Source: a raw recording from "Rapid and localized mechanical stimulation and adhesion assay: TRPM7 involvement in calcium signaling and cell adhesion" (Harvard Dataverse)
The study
The authors built a device that briefly vibrates a soft gel beside a cell, and used it to examine calcium signalling in human umbilical vein endothelial cells (HUVECs) on gels with different coatings, or after siRNA against the ion channel TRPM7. They also measured cell adhesion.

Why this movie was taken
It is one of many single-field recordings made to compare TRPM7 siRNA with non-targeting siRNA. This one is non-targeting (control) siRNA, given 2 days earlier, on fibronectin-coated 20 kPa polyacrylamide at 37 °C. Left: DIC. Right: same field, YPet/ECFP ratio of the Cameleon calcium sensor (higher = more calcium), log colour scale: blue <=1.5, cyan 2.0, green 2.7, yellow 3.7, red >=5. Brightness follows sensor fluorescence; colour in dim areas is unreliable. 40x widefield, pixel size not recorded (about 0.4 µm, inferred). 20 unevenly spaced frames over 0-478 s: every 30 s to 150 s, then 225, 232, 238, 244, 252, 260, 268 s, then every 30 s. The stimulus (probe 6 µm from the cell edge, about 207 Hz) falls in the unfilmed gap between frames 6 and 7 (150-225 s); vibration is not filmed and probe position is not logged. No bleach or drift correction.

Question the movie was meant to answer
Does the calcium ratio in the cell differ before and after the vibration, and if so where and for how long?

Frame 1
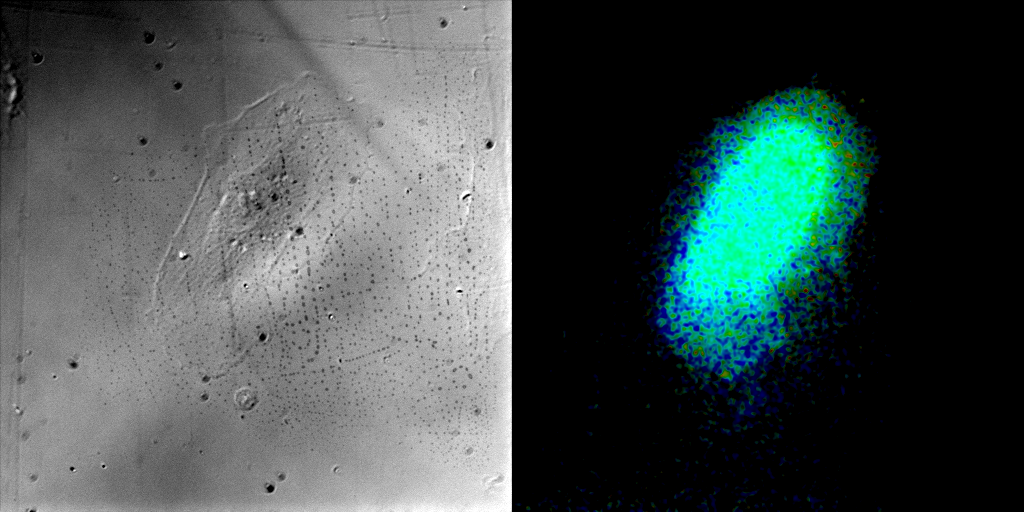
A single endothelial cell is holding its cytosolic calcium at what looks like rest, before any stimulus. It has spread on the fibronectin-coated gel: in DIC a thin lamella with a distinct margin surrounds a thicker, granular centre, where the nucleus and most organelles probably sit. Integrins binding fibronectin would couple the gel to the actin cytoskeleton, so gel movement can pull on the cell.

Endothelial cells normally keep free cytosolic calcium near 100 nM, against millimolar levels outside, by pumping it out across the plasma membrane and into the ER. Opening cation channels or ER release channels lets it rise within seconds. Cameleon reports this because calcium-bound calmodulin folds onto its partner peptide, increasing energy transfer from ECFP to YPet.

The vibration will test whether mechanical strain triggers such a rise. TRPM7, a cation channel with a kinase domain, is one candidate entry route, and should still be present under this non-targeting siRNA.

The ratio now is fairly even across the thick cell body, a little above 2, with no wave or local hot spot. The scattered high and low values in the thin periphery come from weak sensor signal, so they are not evidence of calcium microdomains. One frame cannot show whether this baseline is steady.

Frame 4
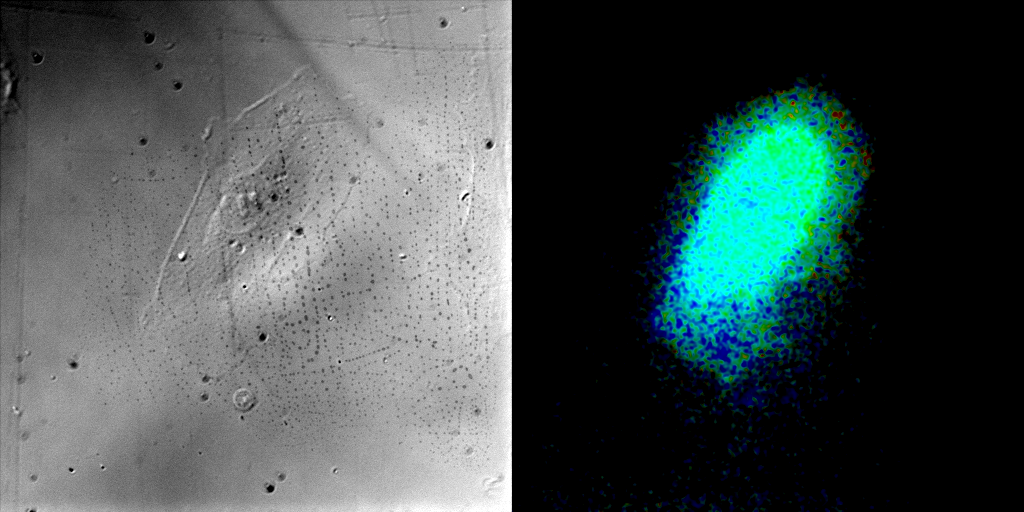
The cell keeps its calcium near rest through this interval, with no spontaneous spike, wave or lasting hot spot in the sampled frames. Pump extrusion and ER uptake are probably balancing a small resting leak, although a transient shorter than the frame gap could be missed. By the filming schedule, this fourth frame is nearer 90 s and still precedes the vibration.

The sensor ratio in the thick body is flat at about 2.16 from 0 to 60 s, then dips by little more than 1% in the last frame. One such dip is no trend; it shows how much the baseline wanders without any stimulus. The higher ratio along one flank and lower along the other is already there at 0 s, so it is no new signal and could reflect channel misalignment.

The cell stays spread but its edge is active. A short fold thickens at the upper corner of the long straight edge, and a small bulge pushes outward where that edge ends at the other corner, probably by local actin assembly. This remodelling needs no stimulus.

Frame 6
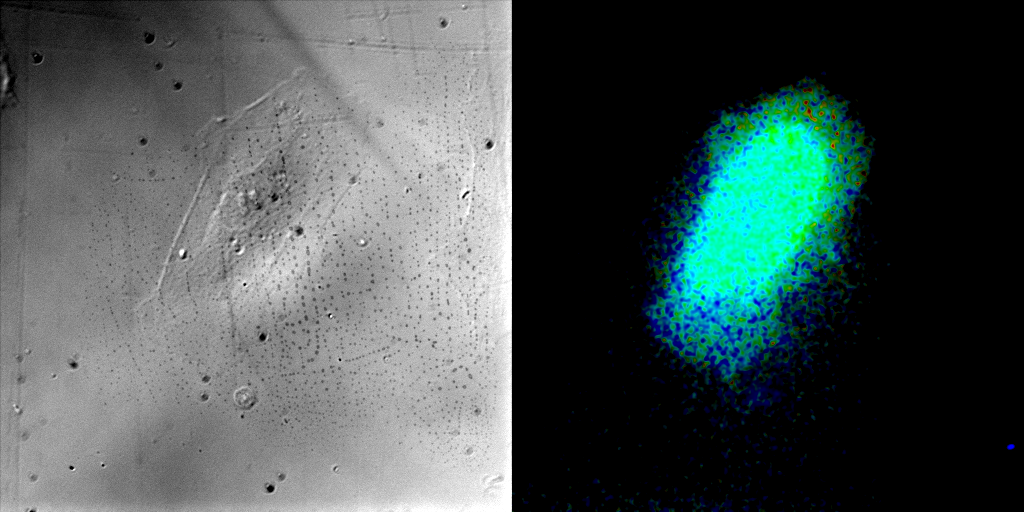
The cell still holds its calcium near rest, and by the filming schedule this sixth frame, nearer 150 s, is the last before the vibration. Across these frames no wave, spike or lasting local rise appears, so influx and removal seem close to balance.

The sensor ratio in the thick body returns from its small dip to about 2.16, its value at 0 s. The baseline is therefore flat to within about 1%, which argues against progressive bleaching of either fluorophore. In the thin end it is lower and noisier, about 1.9. A post-vibration response would have to exceed this wander.

The lamella stays attached while its margin changes. The fold at the upper corner flattens, and the bulge at the other end of the straight edge spreads outward into a thin lobe, by roughly 4 µm since 0 s if the inferred scale holds. Beside it the rounded end margin becomes fainter. Local actin-driven protrusion and retraction are probably under way at resting calcium, before any mechanical stimulus.

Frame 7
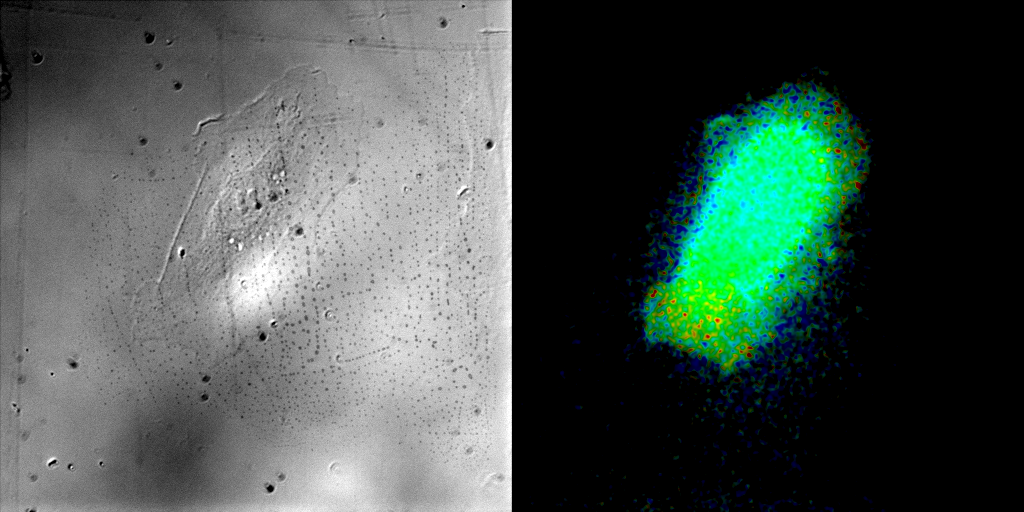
The cell now has raised calcium throughout, with a steep peak in the thin lamella at one end, just past where its long straight edge stops. By the filming schedule this frame is nearer 225 s, the first after the vibration. The Cameleon ratio at that end climbs from about 1.9 to about 2.8 on average, locally above 3. The thick body also rises, from about 2.15 to 2.33, far beyond its 1% baseline wander, and even its far end is up by about 5%.

Such a gradient suggests calcium entering or being released at that end faster than pumps remove it, then spreading into the body by diffusion or a weak ER contribution. In untransfected HUVECs given this stimulus, EGTA abolished most responses and gadolinium or streptomycin reduced the global ones, pointing to entry through stretch-activated channels (PMC3203865). TRPM7 is one candidate here; a small membrane leak could look the same. The probe is unlogged, but a particle beside this end has gone and a shadow lies beyond it, so it was probably applied here. Onset and peak fell in the unfilmed gap.

The end has also changed shape: the lobe now reaches out to an angular tip, while the rounded margin beside it has drawn in.

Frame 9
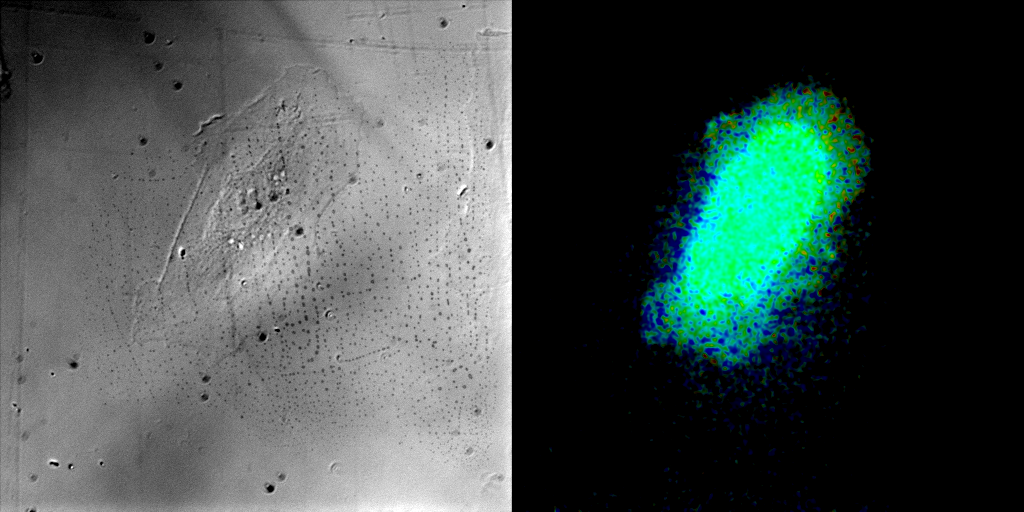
The cell clears most of its local calcium rise within one frame step, but not all of it. By the filming schedule the end falls from a ratio of about 2.8 to 2.2 in 7 s, losing roughly 70% of its rise, and reaches about 2.1 by 238 s, still above its earlier 1.9. Whatever fed the peak must have largely stopped, letting plasma-membrane pumps, ER uptake, buffering and diffusion into the thicker body lower the calcium.

The body recovers more slowly. It goes from about 2.33 to 2.29 and 2.25, above a resting 2.15, and its far part does not fall at all during the first 7 s. Such lag fits calcium leaving the peak and spreading through the cell while removal catches up, with at most a weak ER contribution. No second, regenerative wave is seen. Brief channel opening fits best; a sustained large leak is unlikely, though rapid resealing remains possible.

The DIC shading persists while the ratio falls, then shifts, perhaps as the probe moves away, while the ratio keeps declining smoothly. This argues against shading causing the rise. The end keeps its angular outline.

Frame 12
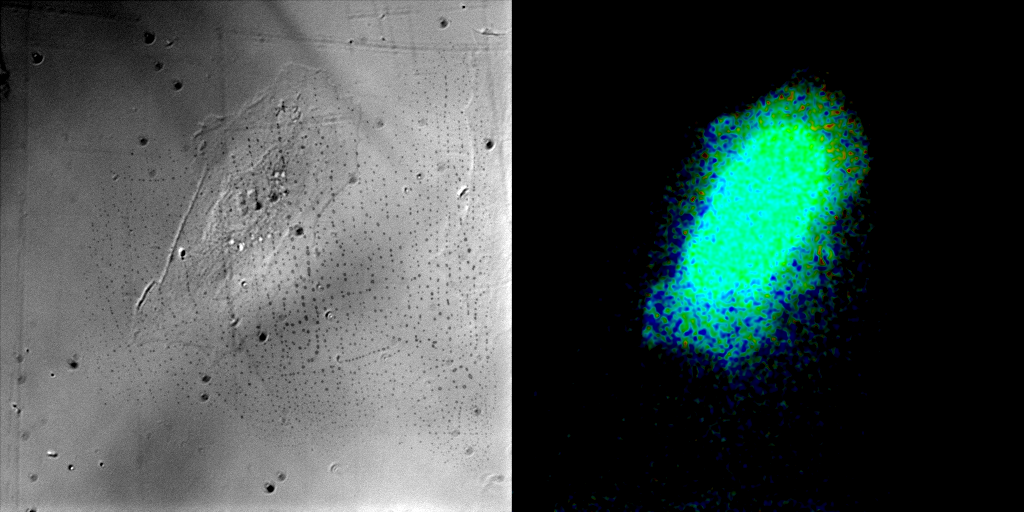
The cell is still bringing its calcium down, with no second rise, wave or rebound. By the filming schedule this interval is about 238-260 s. The Cameleon ratio in the thick body eases from about 2.25 to 2.21, against 2.15 before the vibration, and the end that responded eases from about 2.1 to 2.0, close to its earlier 1.9. Removal therefore exceeds the remaining influx, and a strong continuing leak or lasting channel opening is unlikely. The slow tail, tens of seconds long, probably reflects pumps and ER uptake clearing calcium already spread through the cell.

The lamella keeps remodelling during this recovery. The fold near the upper corner of the straight edge flattens over these frames. At the edge's other end, beside the earlier peak, a short fold appears by 252 s and thickens by 260 s. Local actin-driven ruffling is likely. Calcium can promote such remodelling, but folding at the far corner too, activity at both corners before the vibration, and a delay of about 27 s after the first raised frame make a causal link only a guess. The cell remains attached and spread.

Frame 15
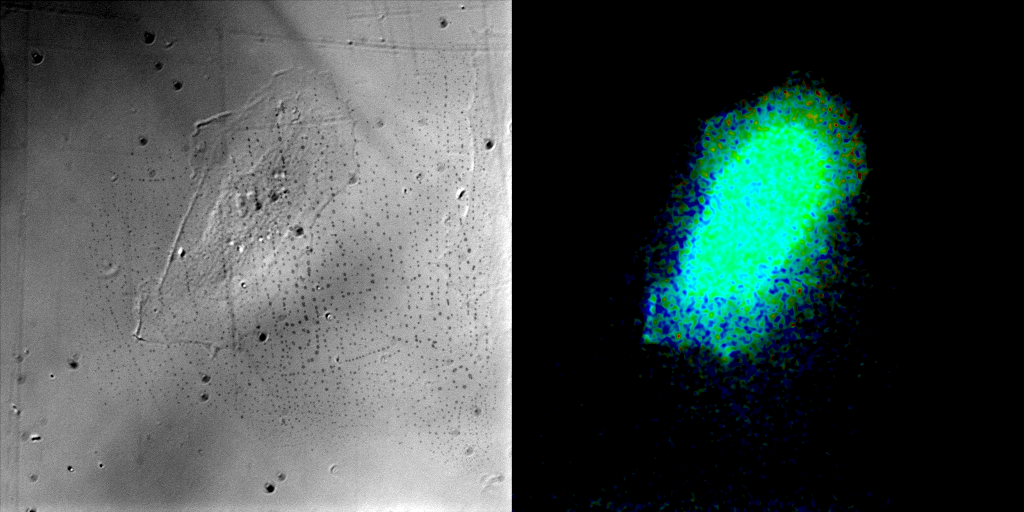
The cell completes most of its calcium recovery while its thin edge remodels: by the filming schedule this interval is about 260-328 s. The end that responded stays just below 2, near its pre-vibration 1.9, with no second rise. The body's Cameleon ratio levels off at about 2.20, roughly 2% above its earlier 2.15. This residue slightly exceeds the pre-stimulus wander, so calcium may be a little raised, but a changed focus or slow fluorophore drift would look the same.

The fold near that end shrinks within about 8 s. Over the next 30 s frames the angular tip sharpens between two straighter, thickened rims, while a ruffle re-forms at the upper corner. A second, short point along the end margin is pulled in toward the cell and shortens to a thick nub. The sensor brightens in the outer rim and in this nub at a ratio near 2, so cytoplasm is probably thickening there as membrane folds or is drawn in, without a calcium rise. An adhesion may pin the tip while actomyosin tension straightens the adjoining edges and retracts the second point. Calcium could have helped start this, but folds at both corners favour ongoing ruffling.

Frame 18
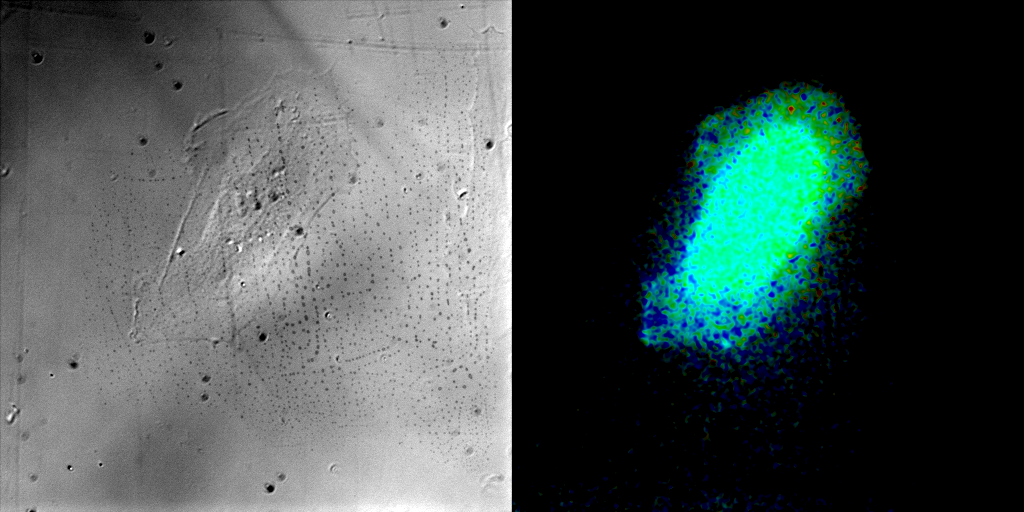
The cell keeps its calcium steady, close to rest, while its margin goes on remodelling. By the filming schedule this interval is about 328-418 s. The end that responded is back at its pre-vibration ratio of about 1.9 from 358 s, with no second rise. The body's Cameleon ratio stays near 2.19-2.21, still 2% or so above its earlier level but no longer clearly falling, so the remaining offset may be slow sensor or focus drift as readily as calcium. A brief spike between 30 s frames could be missed.

At the upper corner, the ruffle thickens into a ridge and then bends into a curved fold set along the edge, probably as actin-driven membrane lifts and folds back. At the other end, the angular tip stays almost in place while its outer rim broadens and blurs, then carries only a thin ridge, and the sensor streak along it fades. The second point keeps drawing in, so the margin between it and the tip becomes nearly straight. A fixed tip fits an adhesion holding it while the neighbouring edge retracts under tension. Ruffling after local recovery strengthens the view that it needs no large, lasting calcium signal.

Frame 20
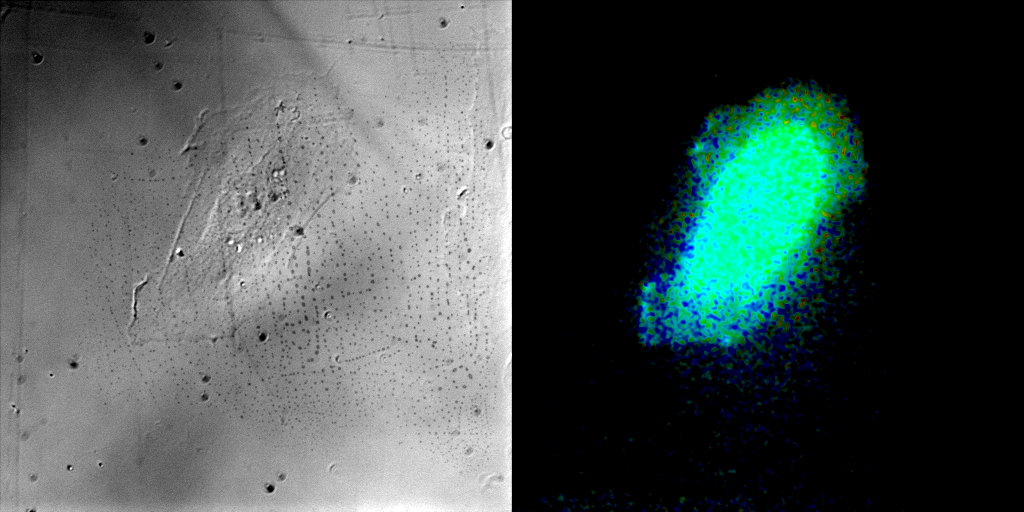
The cell ends the recording with calcium steady and close to rest. The responding end is at its earlier ratio of about 1.9. The body's Cameleon ratio reads 2.18-2.19, marginally above its pre-stimulus 2.15; without a clear trend, and with possible sensor or focus drift, I would not call it a late response.

The margin keeps ruffling at both corners. In the last 30 s the upper curved fold straightens into a short ridge, while a thick fold re-forms beside the angular tip at the end that responded. The sensor brightens there at a ratio near 2, as expected if cytoplasm thickens without calcium rising. The earlier relaxation of this rim was therefore temporary, probably one phase of repeated actin-driven folding around an adhered tip.

Overall, calcium was higher after the vibration throughout the cell, by nearly half in ratio at one end and by about 8% in the thick body. The end lost most of its rise within 7 s and was near baseline after roughly 35-45 s; the body took similar or longer. One cell cannot show that vibration, or TRPM7, caused it.

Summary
This endothelial cell, spread on fibronectin-coated gel, keeps cytosolic calcium low by balancing leak and channel entry against removal by plasma-membrane pumps and ER uptake. Cameleon reports calcium as a change in energy transfer from ECFP to YPet. Times here follow the filming schedule.

From 0 to 150 s the thick body stayed near rest, at a ratio of about 2.15 with roughly 1% wander and no sampled spike. At 225 s, the first frame after the vibration gap, calcium was raised throughout the cell, steeply so in the thin lamella at one end: about 1.9 to 2.8 there, against 2.15 to 2.33 in the body. The end lost about 70% of its rise by 232 s and neared baseline by 260-268 s. The body declined over tens of seconds, probably as calcium spread from the end and pumps and ER uptake removed it. No second rise appeared through 478 s.

Meanwhile the margin kept remodelling. Folds formed and flattened at both corners of the long edge, before and after the vibration, probably through actin-driven ruffling. The responding end became angular, its corner pushing out while the margin beside it drew in.

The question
Answered yes for this cell: the ratio was higher after the vibration than before. The rise was largest in the lamella at one end (about 45%) and smaller, but clear, in the thick body (about 8%) and its far end (about 5%). Frames 1-6 give the baseline, frame 7 (225 s) the highest sampled level, and frames 8-13 (232-268 s) the decay. The end was near baseline after roughly 35-45 s. The body levelled off by about 300 s at 2.18-2.21, up to 2-3% above baseline, an offset that focus or sensor drift could explain.

Onset, true peak and full duration fell partly in the 150-225 s gap. The rise spans several frames and the well-lit body, so noise at the dim end cannot explain it. A second control cell in the dataset shows the same pattern, with a steep rise at one end and a weak one elsewhere, clearing within about 30 s. By the far-versus-near criterion of an earlier study with this device (PMC3203865), both would probably count as local responses, the minority type there. With the probe unlogged and no unstimulated cell, this movie cannot establish that vibration caused the rise, or that TRPM7 carried it.

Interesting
1. The rise was steep at one end and weak elsewhere. This fits brief local entry with diffusion and little regenerative ER release. In earlier work, depleting ER stores or blocking phospholipase C turned most global responses into local ones, while EGTA abolished most responses (PMC3203865). It might instead be the remnant of a larger wave. Confidence is moderate for the gradient and low for its cause. Filming through the stimulus at several frames per second, with external calcium removed or ER stores emptied, would separate these.

2. The responding end changed shape. Its rounded margin at 0 s was already an angular tip with an indrawn edge by 225 s. By 478 s the middle of the end had drawn back by some 8 µm, if the inferred scale holds. Adhesion at the tip and local retraction beside it could explain this. Confidence is moderate for the shape change and low for any link to calcium, because the corner was already pushing outward before the stimulus. Paxillin and F-actin imaging, with myosin inhibition and unstimulated controls, would test it.

3. Ruffling recurred at both corners, before the stimulus and after local recovery. Actin assembly there may need no large, sustained calcium rise. Confidence is moderate, since spikes between frames could be missed. Calcium chelation and Rac or Arp2/3 inhibition during fast imaging would test this.

